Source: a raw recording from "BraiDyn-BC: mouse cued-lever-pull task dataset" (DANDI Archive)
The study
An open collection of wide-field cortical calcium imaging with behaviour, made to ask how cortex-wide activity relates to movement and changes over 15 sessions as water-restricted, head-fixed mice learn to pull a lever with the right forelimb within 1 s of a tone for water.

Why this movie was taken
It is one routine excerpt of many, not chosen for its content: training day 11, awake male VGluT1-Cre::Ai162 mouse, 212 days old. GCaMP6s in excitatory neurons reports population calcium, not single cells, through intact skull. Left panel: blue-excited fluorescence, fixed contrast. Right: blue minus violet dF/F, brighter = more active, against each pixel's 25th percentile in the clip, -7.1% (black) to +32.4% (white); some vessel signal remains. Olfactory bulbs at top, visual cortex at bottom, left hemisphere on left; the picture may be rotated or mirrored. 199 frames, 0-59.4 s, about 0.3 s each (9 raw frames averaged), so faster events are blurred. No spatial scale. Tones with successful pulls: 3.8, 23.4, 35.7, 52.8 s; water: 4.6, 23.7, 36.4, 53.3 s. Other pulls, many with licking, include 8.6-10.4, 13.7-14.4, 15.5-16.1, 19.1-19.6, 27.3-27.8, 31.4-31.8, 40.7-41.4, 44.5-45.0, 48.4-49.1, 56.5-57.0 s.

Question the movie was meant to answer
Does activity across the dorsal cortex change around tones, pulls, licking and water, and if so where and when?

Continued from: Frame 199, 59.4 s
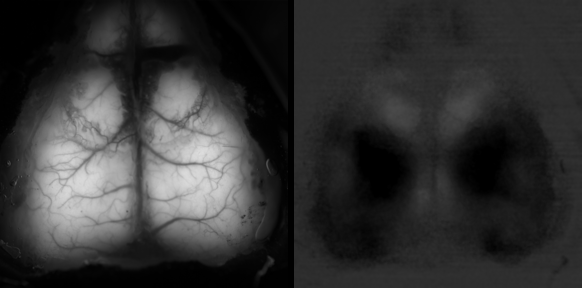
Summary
Excitatory cortical populations cycle through a few bilateral patterns, each lasting about one to four seconds. Medial frontal motor cortex usually rises first, often with lateral whisker or orofacial areas (4.2, 8.7, 13.8, 19.2, 48.3 s), while limb/trunk somatosensory cortex is low or near baseline. Activity then passes to limb/trunk cortex (5.4, 9.6, 20.4, 25.8, 37.2, 49.5, 53.7 s), about 0.9 s later on average. Limb cortex follows the body-load sensor closely (r about 0.8 over 2 s bins) and medial frontal cortex does not (about 0.1), so the limb phase probably reflects movement feedback; it can outlast pulling and lick contacts. Shutdown usually begins frontally. Visual cortex is sometimes last (18.9, 40.5 s), but falls ahead of limb cortex at 21.0, 46.5 and 55.5 s.

The cycle is flexible. No frontal surge accompanied the 15.5, 27.3 or 40.7 s pulls, and the anterolateral rim led at 56.4 s. Near cortex-wide recruitment came with reward (36.6 s) and without it (9.0, 19.5 s). Patterns stayed largely symmetric, so bilateral movement or arousal probably contributes beyond the right forelimb.

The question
Partly answered. Activity changes widely around tones, pulls and water: frontal and lateral areas are high near many pull onsets, and limb/trunk areas during or after pulls, rising before water at the first reward. Similar sequences without tone or water (8.7-9.6, 19.2-20.4, 48.3-49.5 s) favour movement or arousal. Frontal activity preceded three of four tones (22.5, 34.5, 52.2 s), so those tones did not start it.

The movie cannot separate tone, pull and reward effects: they fall within about a second, frames average 0.3 s, and there are only four rewards. Licks and body load are logged, but whisking, posture and face movements are not, and residual blood signal could deepen lows.

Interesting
1. A frontal-retrosplenial state with low limb/trunk cortex appears before three of four tones (22.8-23.1, 34.5-35.7, 52.2 s), before the 31.4 s pull (30.6 s), and weakly at 59.4 s, mostly when body load is low. It also surrounds a missed tone in another session of this mouse, so it does not guarantee a pull. It could be quiet readiness or a spontaneous mode; mice also move less before self-initiated pulls (PMC9671502). The pattern is fairly sure, its meaning is not. Test whether it predicts hits or reaction times.

2. The anterolateral frontal rim rises or persists while medial frontal cortex is low after every reward (7.8-8.4, 28.5, 39.6-40.2, 55.2-56.4 s) and more weakly after some unrewarded pulls (10.5, 33.0, 46.2 s). Lick contacts have stopped each time, so spout licking is not its driver; unlogged mouth movement or preparation to lick could be. Align it to face video and inactivate it optogenetically.

3. Suppression usually starts frontally, but the later order and side vary (18.3, 40.5, 46.8, 55.5 s), so a single front-to-back wave is unlikely. Full-rate imaging with pupil and face video, fuller haemodynamic correction and calcium-insensitive controls could separate a neural sequence from successive loss of input or blood signal.

